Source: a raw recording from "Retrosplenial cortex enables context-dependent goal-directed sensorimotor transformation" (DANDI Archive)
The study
Thirsty head-fixed mice learn to lick for water within 1 s of a 3 ms whisker deflection, but only while one of two background noises plays; licking after a 10 ms tone is always rewarded. The authors image the left dorsal cortex to ask how context changes the flow of activity from sensation to movement.

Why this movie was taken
It is one of many sessions, from a calcium-insensitive control mouse (PB192, female). The marker is GFP (line inferred), so brightness changes reflect blood, movement or stray light, not calcium. One panel shows widefield dF/F through the skull, without resolving single cells: anterior right, lateral up, midline along the bottom; the top right corner is outside the brain. The clip lasts 29.85 s (200 frames, each averaging 15 raw frames at 100 Hz), lightly smoothed, with each pixel's 25th percentile subtracted; grey runs from -2.3% (black) to +3.7% (white). No haemodynamic, motion or bleaching correction was added. Pixels are 27.8 µm; the picture is enlarged 2x. Brown noise plays (whisker rewarded). Events: 2.9 s whisker deflection, first lick about 3.4 s, water; 11.9 s no-stimulus trial, no lick; 20.1 s whisker deflection, no lick. Other movements are not listed.

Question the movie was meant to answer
What brightness changes, if any, appear without a calcium indicator, where, and how do they relate to stimuli and licking?

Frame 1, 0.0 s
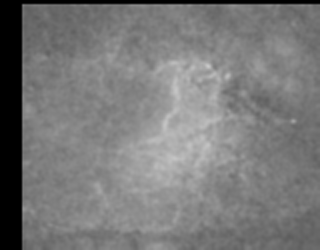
The left dorsal cortex of an awake mouse is seen here through the skull, its tissue expressing GFP and fed by a branching network of pial arteries and veins. GFP does not report calcium, so spiking cannot brighten it directly. Haemoglobin, however, absorbs both the excitation and the emitted light. When active neurons and glia make arterioles dilate, added blood should darken the tissue, typically over about a second or more, whereas constriction or draining lets more GFP light out. Arousal and body movement also change vessel tone, and brain shifts can mimic signals at vessel edges. The session therefore tests how much of a whisker- or lick-related response could arise without a calcium indicator.

No listed stimulus has occurred yet, but the cortex is not uniform. Branching vessels in the central cortex stand out brighter than their surroundings, and a diffuse brightening extends from there toward the midline, while a patch just anterior is darker. Since each pixel is compared with its own low baseline, the bright vessels probably hold less blood, or are narrower, than at their baseline. Small bright and dark spots next to each other at the lateral end of this network could instead reflect slight displacement. A single frame cannot separate these, nor reveal what preceded this state.

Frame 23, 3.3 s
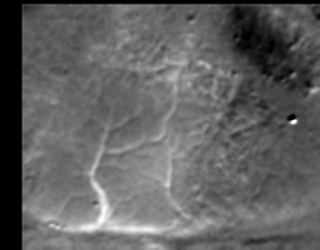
Around its first lick, the mouse probably moves or braces, and both brain position and blood content appear to change. Until 2.7 s the central vessels and the darker patch anterior to them only fluctuated modestly. By 3.15-3.3 s the brain is already shifted, 0.25-0.4 s after the whisker deflection and just before the first recorded lick, so the body movement begins before the tongue reaches the spout. Paired dark and bright spots and relief-like edges across the anterior cortex show a small tissue shift, largely along the mediolateral axis with a smaller anteroposterior part.

The large vessels running to the midline, probably veins draining into the sagittal sinus, brighten along much of their length; the posterior trunk gains about 2% over its surroundings within 0.3 s. Without an equally dark flank, much of this may be blood leaving them, perhaps squeezed out by a pressure change as the animal braces, though displacement could contribute. Arteriole dilation would instead darken tissue, usually more slowly. The broad anterolateral darkening near the brain edge could be added blood, tilt or changed light. None of this is calcium, and this frame cannot separate whisker-evoked from lick-related effects.

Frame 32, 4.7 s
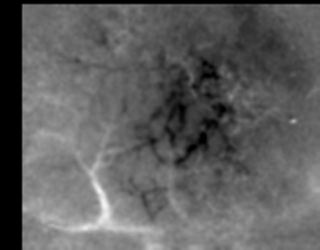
Central cortex now receives extra blood as its surface arterioles probably dilate. A dark, looping network starts to emerge around 4.35 s and is strong by 4.7 s, along with diffuse darkening of the tissue between the vessels. The delay, 1.2 s after the body movement began and about 1 s after the first lick, suits neurovascular coupling, and the interconnected branches resemble arteriolar anastomoses. By the approximate atlas the network lies over tongue and jaw somatosensory cortex and neighbouring jaw motor cortex, which lose about 2%; whisker somatosensory cortex loses under 1%. That place favours licking and mouth movement over the whisker input itself, although water reward and arousal come at the same time and this trial cannot separate them.

The brain stayed displaced until about 4.5 s, then had largely settled back by 4.7 s, as the relief edges and anterolateral darkening faded. The new darkening lacks matching bright flanks, so movement alone explains it poorly. The posterior vein stays bright after this return, supporting reduced blood there, whereas the anterior vein's brightening partly faded, so displacement or bracing probably contributed more. A brief, sharply bounded dark patch at the posterolateral edge was probably a body part shading the light.

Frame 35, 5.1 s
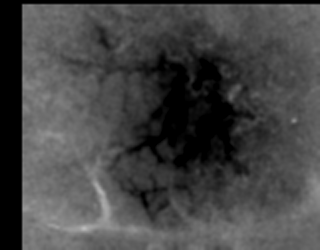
Blood keeps filling the central cortex as arteriolar dilation probably strengthens and spreads through connected branches. The dark vessels broaden, and the tissue between them goes on darkening, more slowly than around 4.6 s but with another clear step from 5.0 to 5.1 s, suggesting that smaller arterioles and capillaries are filling too. The core, over tongue and jaw cortex, has reached the bottom of the grey scale, so its merged outline exaggerates vessel width and hides its true depth; whisker somatosensory cortex beside it has darkened far less. Thinner branches darken toward the midline and posteriorly in the lateral cortex, in keeping with dilation conducted along vessel walls, although a broader neural or arousal drive could do the same.

The posterior vein's tributaries fade toward baseline while its trunk stays brighter, so blood is probably returning to it. The paler anterior vein interrupts the dark branches it crosses, supporting separate arterial and venous responses. With little displacement over this interval, motion cannot explain the sustained growth. In a calcium-indicator mouse, such darkening could offset or mimic a fall in calcium signal.

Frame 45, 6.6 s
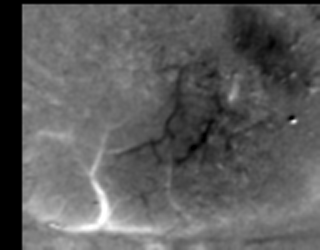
Blood is leaving the central cortex again as its arterioles probably regain tone. The tissue between them stayed dark, with small fluctuations, and reached its broadest merged darkening near 5.8 s, roughly 3 s after the whisker deflection. It then cleared from 6.2 s, while the lateral posterior branches faded. This rise and decline fits a neurovascular response better than a fixed shift of the brain.

Clearing accelerates between 6.3 and 6.6 s, leaving thin dark vessels that probably remain somewhat dilated. As this happens, the posterior vein brightens strongly, the anterior vein reappears, and the anterolateral dark patch returns. A stronger dark-bright pair at the small anterior spot indicates renewed displacement. The mouse is therefore probably moving or bracing again, perhaps squeezing blood from veins and tissue on top of slower arteriolar recovery. No listed stimulus falls here, so this pattern, resembling that at 3.3 s, does not require a whisker deflection, which strengthens a movement explanation for that earlier change.

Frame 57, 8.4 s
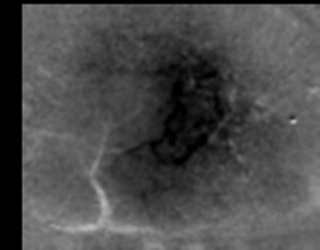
Central cortex fills with blood a second time, with no listed stimulus to trigger it. The first response kept fading until about 7.2-7.5 s, leaving faint vessel outlines. The same connected branches and the tissue between them then darkened from 7.8 s, steeply by 8.1-8.4 s. The arterioles have therefore probably dilated again, and diffuse darkening now reaches lateral cortex posteriorly and tissue toward the midline.

The anterolateral patch had largely gone by 7.8-8.1 s, while the posterior vein dimmed, so the bracing seems to have ended before refilling. A sharply bounded shadow at the posterolateral edge at 6.9-7.2 s, probably a body part as before, supports movement. Refilling follows the disturbance at 6.3-6.6 s by about 1.5 s, much as the first followed that at 3.3 s. Movement or associated arousal could thus drive both without whisker input, though spontaneous vessel oscillation or unlisted licking remains possible.

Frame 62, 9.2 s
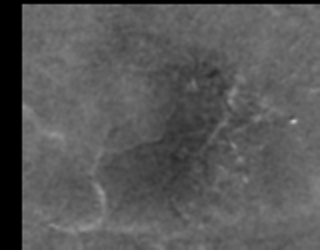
The central arterioles probably constrict back toward resting tone, ending the second filling much sooner than the first. Darkening held until about 8.6 s, then faded quickly between 8.7 and 9.0 s, so the strong phase lasted only about a second. This time the looping branches lose contrast before the tissue does, and by 9.2 s a diffuse dark zone extends toward the midline with only faint vessel outlines. Blood probably lingers in capillaries and venules after arterioles narrow; in other work, these downstream compartments often recover more slowly.

The posterior vein's trunk fluctuates but ends narrower and dimmer, suggesting it is refilling as the bed drains, while the anterior vein re-emerges pale as its surroundings clear. Unlike at 6.6 s, no anterolateral patch or strong venous brightening accompanies the clearing, so bracing is not needed to explain it. A brief rise and fall without a listed stimulus keeps spontaneous vasomotion plausible alongside movement or arousal.

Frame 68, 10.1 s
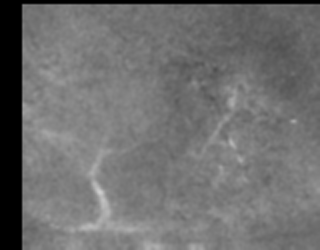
Blood finishes leaving the central cortex before the mouse apparently moves again. The diffuse dark zone fades mostly between 9.2 and 9.4 s, so any lingering capillary and venular blood cleared quickly. Displacement starts only around 9.6 s and peaks at 9.8 s, when vessels across central and lateral cortex gain relief-like edges and the small anterior spot becomes a bright-dark pair along the mediolateral axis. Movement therefore did not start this clearing.

The brain is largely back in place by 9.9 s, yet the posterior vein then shines brighter and broader along its trunk and stays so at 10.1 s. This supports reduced venous blood, perhaps pressed out during bracing, over a simple shift. The anterolateral darkening also outlasts the relief edges, so lateral displacement alone cannot explain it; added blood, tilt or changed light remain possible. No stimulus is listed here. If movement drives the refilling, central darkening should return at about 11-11.5 s.

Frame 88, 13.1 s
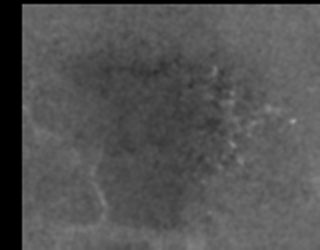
The mouse probably keeps making brief movements, and its cortex takes on blood with each one. The brain shifts for a single frame at 10.5, 11.85 and 12.9 s, and brightness falls across most of the field within the same 0.15 s, by about 0.4, 0.3 and 0.7%. The first darkening deepens until about 10.7-10.9 s and has largely cleared by 11.6 s, and the second stays faint. After a pale spell near 12.6 s the third is the strongest, reaching from lateral posterior cortex to the midline by 13.1 s. The first roughly fits the delayed filling expected after the 9.8 s movement, but its start coincides with a new shift.

Such an abrupt fall is fast for arteriolar dilation, which in other work starts about 0.6 s after locomotion begins (PMC7556878). A pressure pulse that backs blood up into veins and small vessels fits better: the posterior vein dims more than the tissue, and the dark looping branches of the earlier fillings hardly reappear. Changed light from a slight tilt could add to it.

The third darkening follows the unrewarded no-stimulus trial by about 1 s, but nothing was delivered, and the shift at its onset points to body movement instead. Which movement this was cannot be seen.

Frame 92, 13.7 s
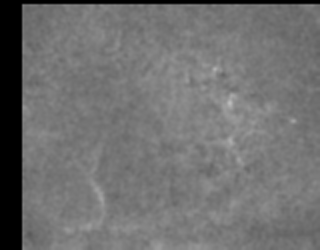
Central cortex loses the added blood over about half a second, more slowly than it arrived. The darkening persists at 13.2 s, eases at 13.3 s and is nearly gone by 13.5 s. Tissue around the anterior vein clears first and ends slightly paler than its surroundings, while posterior and lateral cortex lag. The brain had settled back by 13.1 s and stays still, so displacement cannot explain the recovery. A pressure pulse relaxing and letting the bed drain into veins would suffice; resistance vessels may also narrow, but nothing here shows it.

Small pale flecks and a short pale vessel at the anterior edge of the cleared zone were already there during the filling, so they do not mark this drainage. Lateral cortex also brightens slightly at 13.7 s, suggesting a small widespread component. The posterior vein only fluctuates between frames, perhaps with breathing.

Spontaneous vasomotion explains these recent darkenings poorly: in awake mice it has been studied at 0.05-0.25 Hz (PMC12361817), whereas they began 1-1.4 s apart, each with a brain shift. In other work, twitches and small postural changes drive vascular signals that are easily mistaken for vasomotion (PMC8802326).

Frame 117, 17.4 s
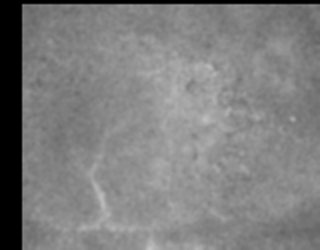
Central cortex becomes drained of blood and mostly stays so, after two weak darkenings that each begin with a brief brain shift. The brain moves at 14.55 s and again at 15.75-15.9 s, and the field darkens by about 0.5 and 0.6%, recovering over half a second or so. Whisker and tongue and jaw cortex darken about equally, without a dark branching network, so a widespread pressure or illumination change fits better than local arteriolar dilation.

The second movement goes both ways. At 15.75 s it repeats in miniature the pattern of 3.3 s, with a dark anterolateral patch, sharper pale veins and a dark-bright pair at the anterior spot; one frame later the pair has reversed and the field darkens. The direction of displacement thus seems to go with the vascular change, as if the two phases raised and lowered venous pressure in turn, although tilt could mimic part of this.

From 16.8 to 17.4 s, apart from a dip near 17 s, the central tissue is paler than its surroundings, which uniform light cannot explain. The posterior vein brightens into a lateral tributary, suggesting low blood volume in both tissue and veins. No dark network follows either shift by 17.4 s, so such brief movements do not reliably trigger the delayed arteriolar filling that followed the longer bouts at 3.3 and 6.6 s.

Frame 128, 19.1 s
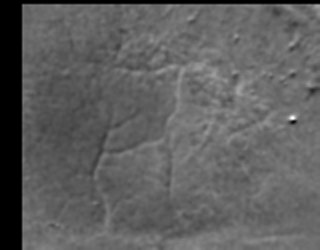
The mouse probably moves twice, and a widespread darkening begins around the first, smaller displacement at 18.0 s. The darkening deepens and outlasts the relief edges at 18.3 s, so displacement alone cannot explain it; a body-wide pressure or arousal change adding blood, or altered light, could. Central cortex stays relatively pale, without a dark branching network, so this still does not resemble the earlier local arteriolar filling. The posterior vein loses most of its brightness by 18.3 s and only partly regains it by 18.8 s, suggesting brief venous refilling.

The brain then shifts abruptly between 18.8 and 19.1 s. Paired edges line the veins and their connecting branches, including vessels running toward the midline, so the shift has an anteroposterior component as well as the mediolateral one shown by the anterior spot. These edges mark position, not vessel diameter. This movement precedes the 20.1 s whisker deflection, so filling soon afterward could not be credited to whisker input alone.

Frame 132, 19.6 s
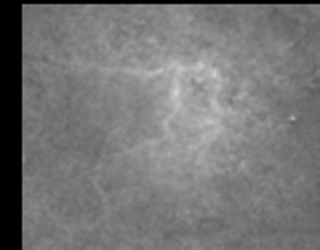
The central arterioles probably constrict just before the whisker deflection, narrowing the same kind of looping, connected network that darkened at 4.7-5.1 s. The brain settles back by 19.2 s, removing most relief edges. Central tissue then pales diffusely by 19.4 s, and the branches brighten from 19.5 to 19.6 s without matching dark flanks, so lost blood explains them better than displacement. Falling pressure could also shrink these vessels, and a mild brightening elsewhere suggests a body-wide component. In other work, noradrenaline released by the locus coeruleus can tighten small vessels in some brain regions while flow rises in others (PMC12516802), a possible link to the preceding movement.

The posterior vein does the opposite: its trunk and midline outflow are bright at 19.2-19.4 s, then dim by 19.6 s. It probably regains blood as the central bed drains, supporting separate arterial and venous responses.

With the whisker deflection still about 0.5 s away, the pre-stimulus baseline is already shifting. Later darkening could therefore be recovery from this constriction or delayed movement-linked filling rather than a whisker response.

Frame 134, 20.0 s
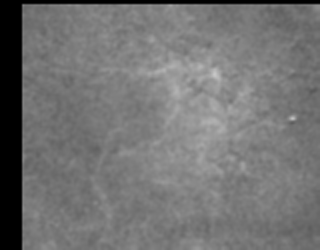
The central arterioles refill toward baseline before the whisker deflection arrives, so blood is already returning without whisker input. The pale looping branches lose contrast by 19.8 s and fade further by 20.0 s, most clearly along the branch running toward the midline, while the tissue between them stays mildly pale. The larger vessels therefore seem to recover before the small-vessel bed, although lingering paleness there could also be part of the slower widespread change.

The branches brightened and faded within about half a second, which is fast for smooth muscle to contract and relax. I earlier favoured active constriction, but a passive pressure swing after the movement now deserves equal weight. The anterior spot's slightly stronger bright-dark pair suggests a small new displacement, which may also produce the fine line beside it.

The coming whisker trial thus starts during vascular recovery, and any darkening that simply continues this trend cannot be credited to the whisker.

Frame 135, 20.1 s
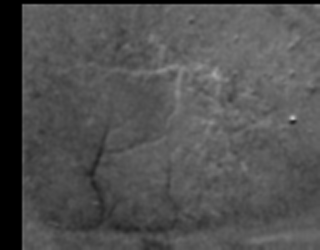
The mouse probably moves just as the whisker deflection arrives, and its draining veins seem to fill abruptly from the midline side. Within one step of about 0.15 s, the posterior vein switches from pale to dark and the medial stretch of the anterior vein darkens, while their lateral branches stay pale. This gradient suggests blood backing up from the sagittal sinus, perhaps because bracing raises venous pressure. The rest of the cortex darkens too, by about 0.9% across the field and 1.1% centrally, the largest single step since the clip began. Added blood or altered light could contribute.

The anterior spot's stronger bright-dark pair shows a mediolateral brain shift, which could also explain much of the new dark line beside the sinus. It explains less well the darkening along veins that run mediolaterally, although an anteroposterior component may add to it.

Arteriolar dilation evoked by the whisker would be too slow. A whisker-triggered startle remains possible, but the slight displacement at 20.0 s hints that movement began earlier, and similar shifts at 12.9, 14.55 and 18.0 s darkened the field and dimmed this vein with no stimulus. The longer bouts at 3.3 and 6.6 s pushed the brain the opposite way and paled the veins, so the vascular effect depends on the movement.

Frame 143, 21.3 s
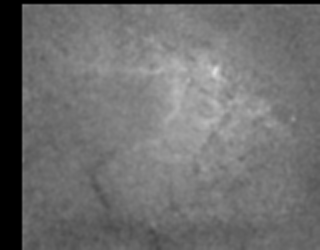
Central cortex drains again after a brief, field-wide filling, and 1.2 s after the whisker deflection it shows no dark arteriolar network. The relief edges are gone by 20.3 s, yet the posterior vein stays dark and the darkening reaches its lateral tributaries, supporting real venous filling over displacement alone. Posterior tissue looks darkest at 20.3-20.6 s only because central cortex started paler: whisker, tongue and jaw, auditory and frontal areas all fell by roughly 0.9-1.1%. The vein fades into this darker tissue, as if pressure had pushed blood into the bed. The fall began with the movement and is so uniform that a barrel-cortex response is unlikely.

From 20.7 s the whole field pales, most in central cortex, where branches re-emerge by 20.9 s and the tissue between them whitens by 21.3 s. Resistance vessels probably narrow, or pressure falls; the widespread component favours a body-wide cause. The posterior trunk stays slightly dark, perhaps receiving the drained blood.

The first trial's network emerged about 1.4 s after its deflection, so the comparison with this no-lick trial is still open.

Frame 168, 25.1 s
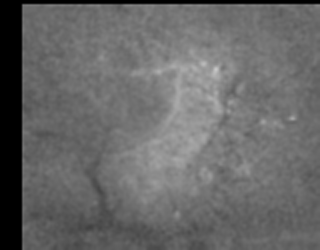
Central cortex stays low in blood through the window in which the first trial filled, so the second whisker deflection evokes no comparable arteriolar dilation. The earlier response emerged by about 1.4 s and lasted about 3 s, so these samples, reaching 5 s after this deflection, should have caught it. Whisker input alone therefore seems insufficient, and licking, water, movement or arousal become likelier drivers of the first filling. This is only one trial, however, and its already constricted baseline could have masked a small response.

The looping branches instead turn pale and sharp by 23.9 s, and the tissue between them is palest at 24.2-24.4 s, supporting sustained arteriolar narrowing. The mouse probably makes two more brief movements: the brain shifts for one frame at 21.45 and 22.8 s, and the field darkens with each, by about 0.25 and 0.7%, before recovering within a second. After the second shift the posterior vein and the outflow near the midline are strikingly dark at 22.95 s, with the brain back in place, and stay dark to 23.9 s, so blood probably lingers in the veins after a pressure pulse. The posterior vein is dark again at 25.1 s.

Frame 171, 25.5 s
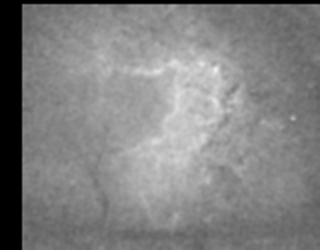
Central cortex loses still more blood as its looping branches, probably arterioles, narrow further. The whole field pales by 25.4 s and more steeply by 25.5 s, gaining about 0.7% in 0.3 s, while the tissue over tongue and jaw cortex gains about 1.1%. A kinked branch and its side loops sharpen within this drained zone.

The pale branches lack matching dark flanks. The anterior spot forms only a brief bright-dark pair at 25.4 s, so a small displacement cannot explain the lasting paleness. The posterior vein's dark trunk eases a little after 25.1 s and then keeps its contrast with the tissue beside it, so it does not obviously gain the blood that leaves the bed.

A 0.3 s change this broad is fast for smooth muscle alone, so a body-wide pressure fall or a change in light probably adds to sustained constriction. At more than 5 s after the deflection, with no listed event, a whisker response is unlikely.

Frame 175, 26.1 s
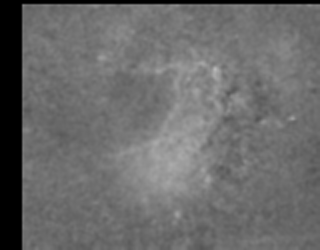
The central cortex refills with blood within about half a second, as the mouse probably makes another brief movement. Its branches are still sharply pale at 25.6 s. By 25.8 s the brain has shifted, with relief edges in the anterior cortex and a bright-dark pair at the anterior spot, and the whole field has begun to darken. The edges are gone by 25.9 s, yet the darkening deepens and the branches fade almost completely by 26.1 s. Central cortex over the tongue and jaw area falls by about 1.3%, twice as much as the whole field. Added blood explains this better than displacement, although changed light could contribute. Tissue nearer the midline stays paler, so the refilling is uneven.

The posterior vein and the midline outflow darken sharply only with the shift, and the vein has nearly faded by 25.9 s. Displacement or a brief venous pressure pulse therefore fits better here than lasting filling like that after 20.1 s.

The abrupt start, with the shift, matches the steps at 20.1 and 22.8 s. The continued central darkening over the next 0.3 s may be the bed filling from that pulse, or arterioles regaining width after their strong constriction.

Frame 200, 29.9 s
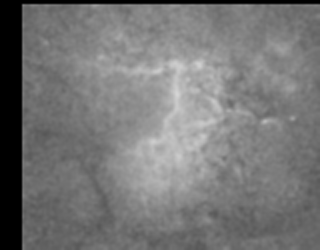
Central cortex returns to its drained state as its resistance vessels probably narrow again, but sudden fillings keep interrupting it. The looping branches re-emerge pale by about 27 s, dim as the whole field falls by 0.5% in one step at 27.45 s, and sharpen again by 28.4 s. The field then drops by another 0.5% at 28.65 s, as relief edges and a bright-dark pair at the anterior spot show the brain shifting, and central cortex stays darker until about 29.4 s. Finally the branches and the tissue between them brighten to 29.9 s. The whole field also pales at the end, so falling pressure or altered light probably adds to vessel tone. The 27.45 s drop shows no clear shift, so a pressure change can come with little visible brain motion.

The posterior vein is dark again from 26.3 s and stays darker than its surroundings to the end, deepest at 27.45 and 28.65 s. Displacement probably exaggerates the dark vein and midline line in the second case, but the vein was dark before and outlasts the edges, so lasting venous filling is likely.

No listed event falls here, yet vessels and tissue still change by percent-scale amounts. Without a calcium indicator, blood and movement alone can thus produce structured signals, largely not locked to the whisker stimulus in this clip.

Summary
GFP supplies a steady fluorescence that haemoglobin dims, so the cortex reveals its changing blood content without a calcium sensor. Just after the first whisker deflection and before the first recorded lick, the brain shifted and its veins paled (3.15-4.5 s). A looping, probably arteriolar network over tongue and jaw cortex darkened from 4.35 s, merged with the surrounding tissue near 5.8 s and cleared from 6.2 s. A second, unlisted bout with the same displacement, venous paling and body-part shadow (6.6-7.1 s) preceded refilling of the same network from 7.8 to 9.0 s. Central cortex then recovered gradually and by about 17 s was as pale as before the trial. Superimposed on this recovery were brief brain shifts in the opposite direction (9.8, 10.5, 11.85, 12.9, 14.55, 15.9, 18.0, 18.9, 20.1, 21.45, 22.8, 25.8 and 28.65 s). All but the first brought a field-wide darkening in the same 0.15 s, averaging about 0.4%, that mostly recovered within a second. The second whisker deflection (20.1 s) coincided with the largest such step and evoked no central network. The posterior vein, mostly pale until 19.4 s, was often dark from 20.1 s. Vessel identities and drivers are inferred.

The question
Partly answered. Brightness changes substantially without a calcium indicator, in three ways. First, a delayed, local darkening follows the lick trial: tongue and jaw cortex falls by more than 3% to the bottom of the grey scale, and whisker cortex by about half as much. Whisker input looks neither sufficient nor necessary. The no-lick whisker trial evoked no comparable network (21.3-25.1 s), while in another session of this mouse the same network followed all three first licks, one of them cued by a tone. A second GFP mouse also darkened there about 2.5 s after its two rewarded licks, and less after an unrewarded one. Second, brief body movements give fast, field-wide dimming, deepest along the posterior vein; the one at 20.1 s could be mistaken for a whisker response. Third, displacement leaves relief edges (3.3, 9.8, 19.1 s). In red-fluorescent control mice, a short whisker stimulus likewise evoked no clear response (PMC8285666). Licking, water, bracing and arousal remain inseparable here, and small stimulus-locked responses could be hidden.

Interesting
1. Central branches and the posterior vein often change oppositely: dark and bright at 8.4 s, pale and dark at 29.9 s. Blood may shift between compartments. Confidence is moderate, because both were pale at 17.4 s and the vein's reversal began with movement at 20.1 s. Motion-corrected, two-wavelength reflectance with vessel-diameter imaging would test this.

2. Brief shifts recur, with a median spacing of about 1.35 s, and nearly all dim the cortex at once, whereas the longer bouts at 3.15 and 6.6 s displace the brain the other way, pale the veins and are followed about 1.2 s later by arteriolar filling. Brief bracing might raise venous pressure, while mouth or limb movement recruits neurovascular coupling; in other work, small twitches can raise intracranial pressure (PMC8802326). The timing is firm within this clip, the cause is a guess, and light changed by tilt is not excluded. Video, respiration and neck-muscle recordings would test it.

3. Central cortex is pale before the lick trial and again from about 17 s, so the late paleness may be a return to the resting state after lick-linked filling rather than a new constriction. A slow arousal state that coincides with not licking could add to it. Confidence is low from one clip, because the baseline is each pixel's own 25th percentile. Comparing pre-stimulus vessel state with pupil size and hit or miss outcome would test it.

